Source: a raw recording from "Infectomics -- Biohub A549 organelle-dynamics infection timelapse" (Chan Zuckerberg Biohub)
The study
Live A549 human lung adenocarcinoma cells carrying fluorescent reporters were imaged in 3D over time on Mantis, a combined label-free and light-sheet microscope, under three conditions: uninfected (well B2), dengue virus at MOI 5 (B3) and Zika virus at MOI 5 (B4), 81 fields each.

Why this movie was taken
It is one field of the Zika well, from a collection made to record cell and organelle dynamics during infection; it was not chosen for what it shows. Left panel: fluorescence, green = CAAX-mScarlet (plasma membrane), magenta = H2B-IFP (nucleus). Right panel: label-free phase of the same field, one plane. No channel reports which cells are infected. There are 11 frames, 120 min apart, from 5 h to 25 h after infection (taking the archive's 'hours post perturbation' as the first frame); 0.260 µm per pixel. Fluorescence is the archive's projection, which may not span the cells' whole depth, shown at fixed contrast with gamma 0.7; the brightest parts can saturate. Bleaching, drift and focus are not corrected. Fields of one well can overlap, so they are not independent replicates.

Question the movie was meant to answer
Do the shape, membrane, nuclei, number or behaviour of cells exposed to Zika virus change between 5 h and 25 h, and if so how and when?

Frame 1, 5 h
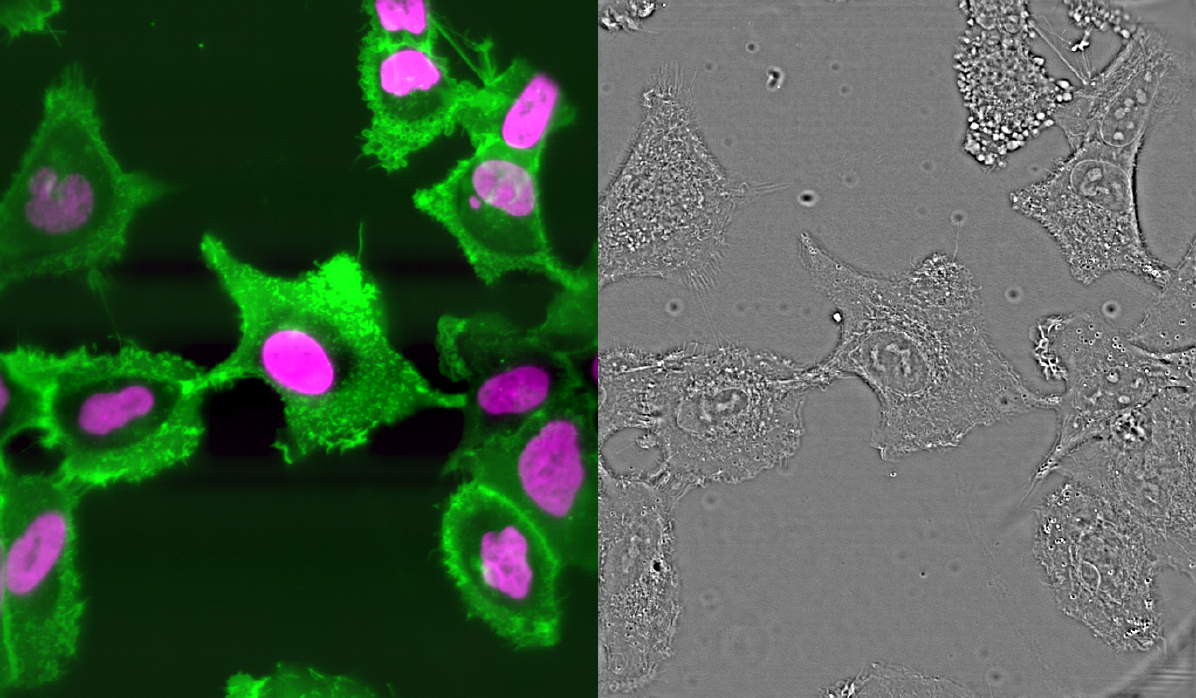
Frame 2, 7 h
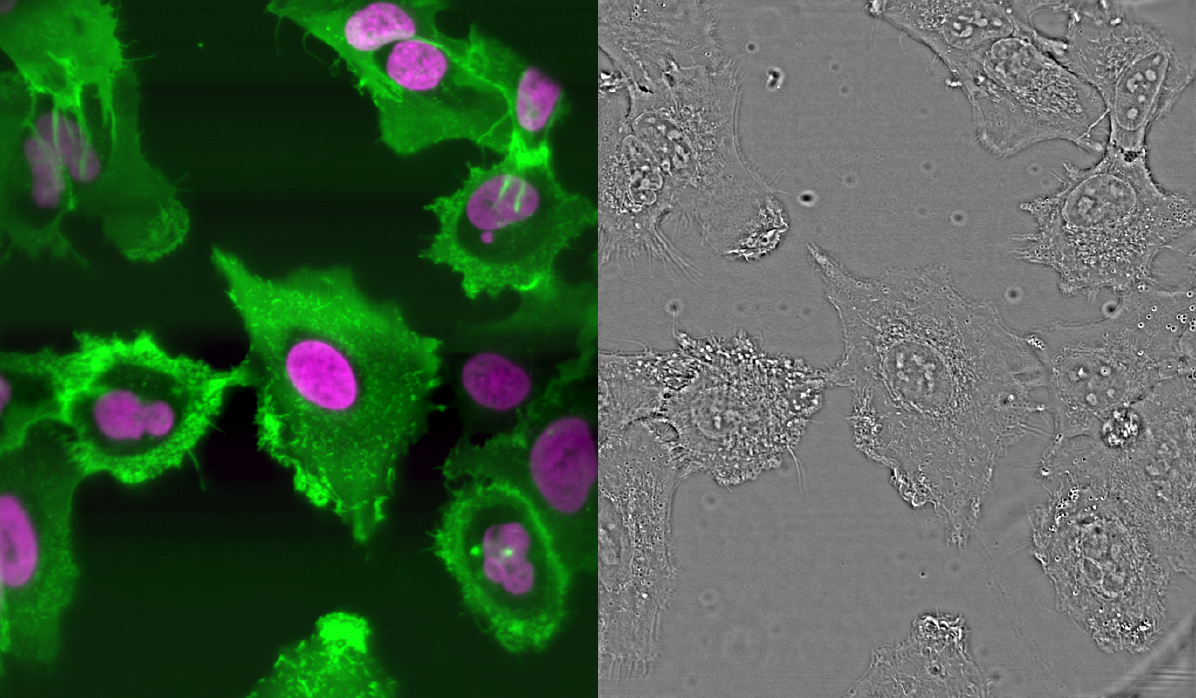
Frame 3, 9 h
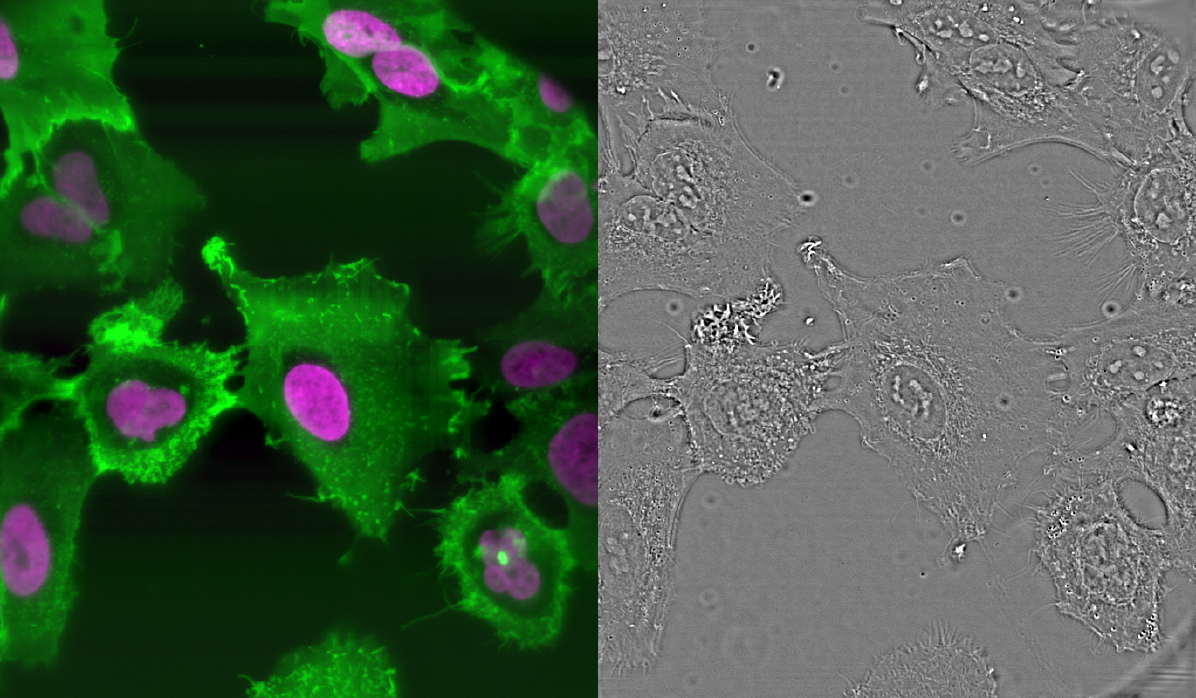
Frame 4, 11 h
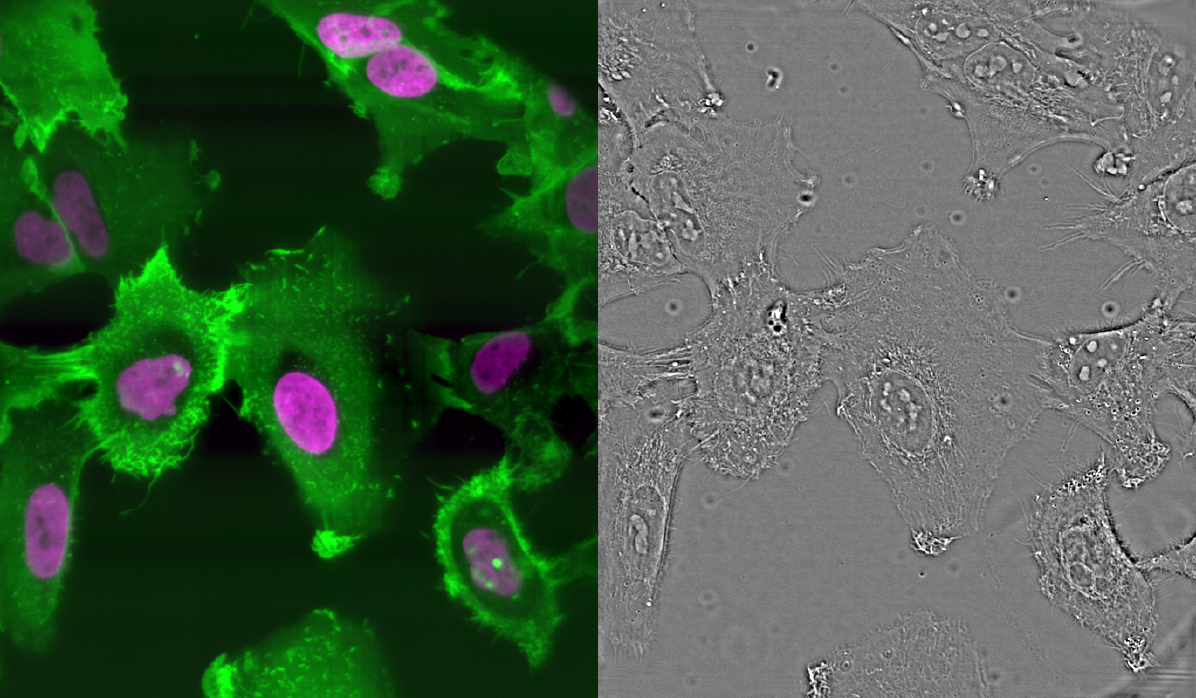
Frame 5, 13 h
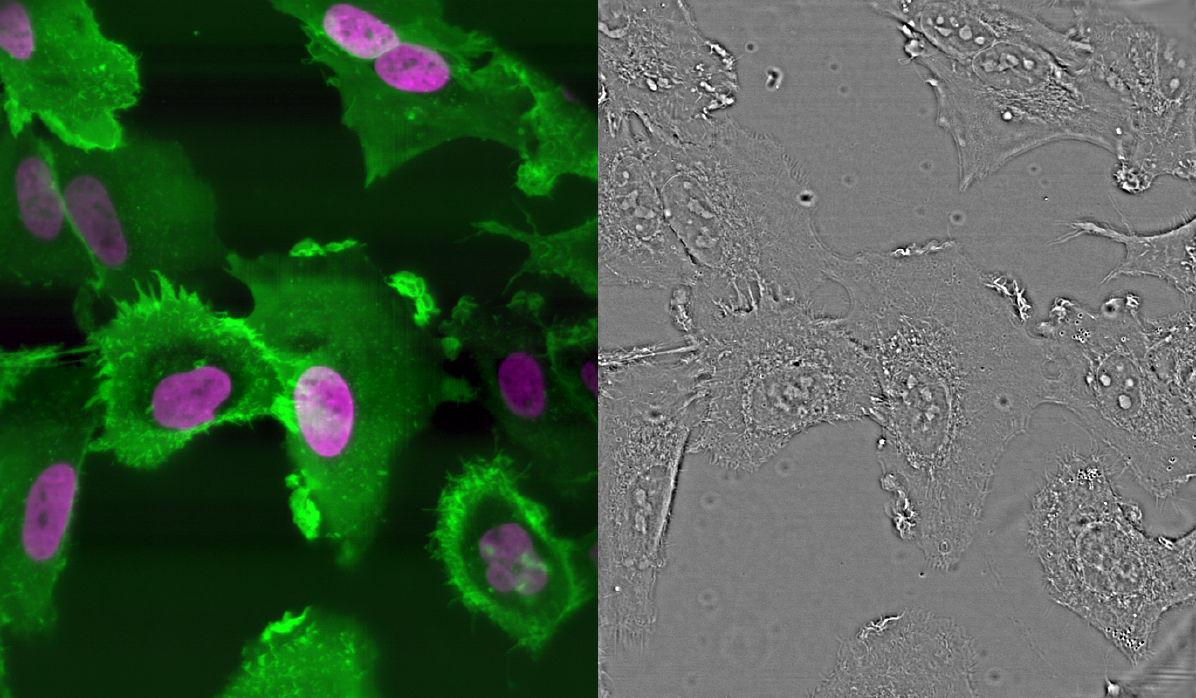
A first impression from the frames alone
The lower left 'dying' cell may be in the same reversible bleb state from which two other cells recovered. Seen: the cluster of refractile blebs at 23 h resembles the top pair at 5 h and the upper cell at 15 h in phase, and both of those respread within 2-4 h. By 25 h the lower left cell is smoother and rounder, with one visible H2B body. Established: cells bleb during late mitosis and early respreading, and when detaching, as well as in apoptosis. Inference: the separate H2B bodies at 23 h could be a division cut by the field edge, leaving only the upper left cell as a strong death. This matters because the lean toward viral killing rests on very few events.

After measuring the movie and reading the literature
Edge cell's blebs look terminal, not reversible
A bubbling lung cell at the edge of a Zika-well field, proposed to be one that might recover as two neighbours did, looks more like the dying cells in these movies than like the recovering or dividing ones, but this is one cell, cut by the edge, in a recording that ends too early to prove its fate.

The first reader asked whether a cell at the lower left edge, read as dying, might be in the reversible blebbing state from which two other cells recovered. The decisive tests, namely the rest of the cell, its z-stack, later frames and a death reporter, cannot be run here, so what follows is a judgement on one cell.

The caution behind the question is sound. In this field a pair blebbed at 5 h is flat by 7-9 h, and a cell blebbed at 15 h is flat by 19 h. A third episode, in Zika field 005005, lasts from 5 to 9 h and ends in a flat cell with a whole nucleus from 11 h. Blebbing alone is therefore not death.

The lower-left cell differs from all three. It is flat until 21 h. At 23 h it is a cluster of refractile blebs on retraction fibres, with an irregular H2B body plus a 4 µm satellite. Its peak phase contrast, 102, exceeds the recoverers' 76-81. Only 4 regions in 66 frames reach 100, and the other three are cells with condensed or fragmented H2B. Clipped pixels agree.

Several measurements go the other way. That cutoff was chosen afterwards. Two cells with whole nuclei reach 86-88, and round debris in an uninfected field reaches 88-92. One fragmented cell scores only 77. Bleb size overlaps with a recovering cell. Patchy H2B occurs in the third recoverer. By 25 h the blebs are gone, as recovery would also predict.

Division explains two H2B bodies and retraction fibres, but the mitotic figures measured in uninfected fields are smooth spheres and the satellite is small for a daughter. At 25 h the visible part is smooth but not respread, and its dim H2B lies in a small refractile compartment. Blebbing followed by swelling is a published end of apoptosis (PMC5216131), so smoothness is not evidence of recovery. Focus or edge artefact is unlikely: the phase background and other edge strips are stable at 23 h. Projection and cropping may distort how the H2B looks, not whether blebs are there.

My inference is death about 70%, division about 15%, reversible blebbing about 13%. Mechanism, infection of this cell and viral cause are untested; one probable death also sits in a corner of an uninfected field. Zika-driven rounding of A549 cells from around 24 h is known (PMC9431523), as is recovery from blebbing (PMC5655817). The record has no paper. Nothing here is new biology; the practical point is that neither bleb presence nor bleb size should be used to count deaths in these movies.

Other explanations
1. Division cut by the edge (about 15%). For: retraction fibres at 23 h; two H2B bodies; a round smooth body at 25 h; in an uninfected field a pair with H2B in several pieces is followed by two bright nuclei (field 000004, 21-23 h). Against: the 4 mitotic figures measured in uninfected fields are smooth and round in phase (57-68) without refractile blebs; the satellite is much smaller than a daughter chromatin mass. No metaphase was seen, but 2 h sampling could miss one.
2. The same reversible blebbing as the recoverers (about 13%). For: bleb size overlaps with the 15 h upper cell; blebs are gone by 25 h; reversible blebbing can last at least 4 h and show patchy H2B (field 005005), so a slower recovery is possible. Against: contrast is above 3 of 3 recovery episodes; H2B is in two bodies; no respreading is visible at 25 h.
3. Focus, edge, projection or display artefact (about 2%). The change appears in phase (a single plane) and in both fluorescence channels, and other edge strips and the phase background do not change at 23 h. Projection and edge cropping could exaggerate the separation or dimness of the H2B bodies, and clipping limits the contrast scale, but they would not create the blebs.

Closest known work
Nearest: PMC5216131 (passages read): apoptotic cells, including virus-infected ones, bleb and then balloon in secondary necrosis. Same sequence as 23-25 h here; differs in cells (macrophages, 293T) and virus (VSV) and has direct death readouts.
PMC9431523 (passages read): A549 with Zika MR766; impedance starts to fall around 24 h with more cell rounding, reaching baseline around 60 h. Same cell line and virus species; population readout, no bleb fates.
PMC5655817 (passages read): anastasis review; cells that shrank and blebbed recovered after the toxin was removed. Blebbing alone is not proof of death; toxin model with caspase activation.
PMC11205186 (passages read): label-free classifier separating mitosis (round) from apoptosis (blebbing, shrinkage) in phase images; HeLa, no virus.
PMC6391022 (not opened; opening lines): says blebs occur in spreading, cytokinesis and apoptosis.
Left as new: nothing in biology; only a description of bleb fates in this dataset.

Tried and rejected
Finding the rest of the cell in fields 005005 and 007006: best offsets were inconsistent between frames and channels, so no usable overlap; the self-match control worked. LoG bleb diameters: the median sat at the lower scale limit for every cell. Granulometry: separates the top pair but not the 15 h upper cell. Phase contrast of 84 or more as a death test: rejected, because intact cells and round debris also reach 84-93. Absolute H2B compaction: not usable, because the edge cuts the nucleus and signal falls over time. The dengue field and two further Zika fields were not opened (limit of 5). Raw z-stacks are not available.

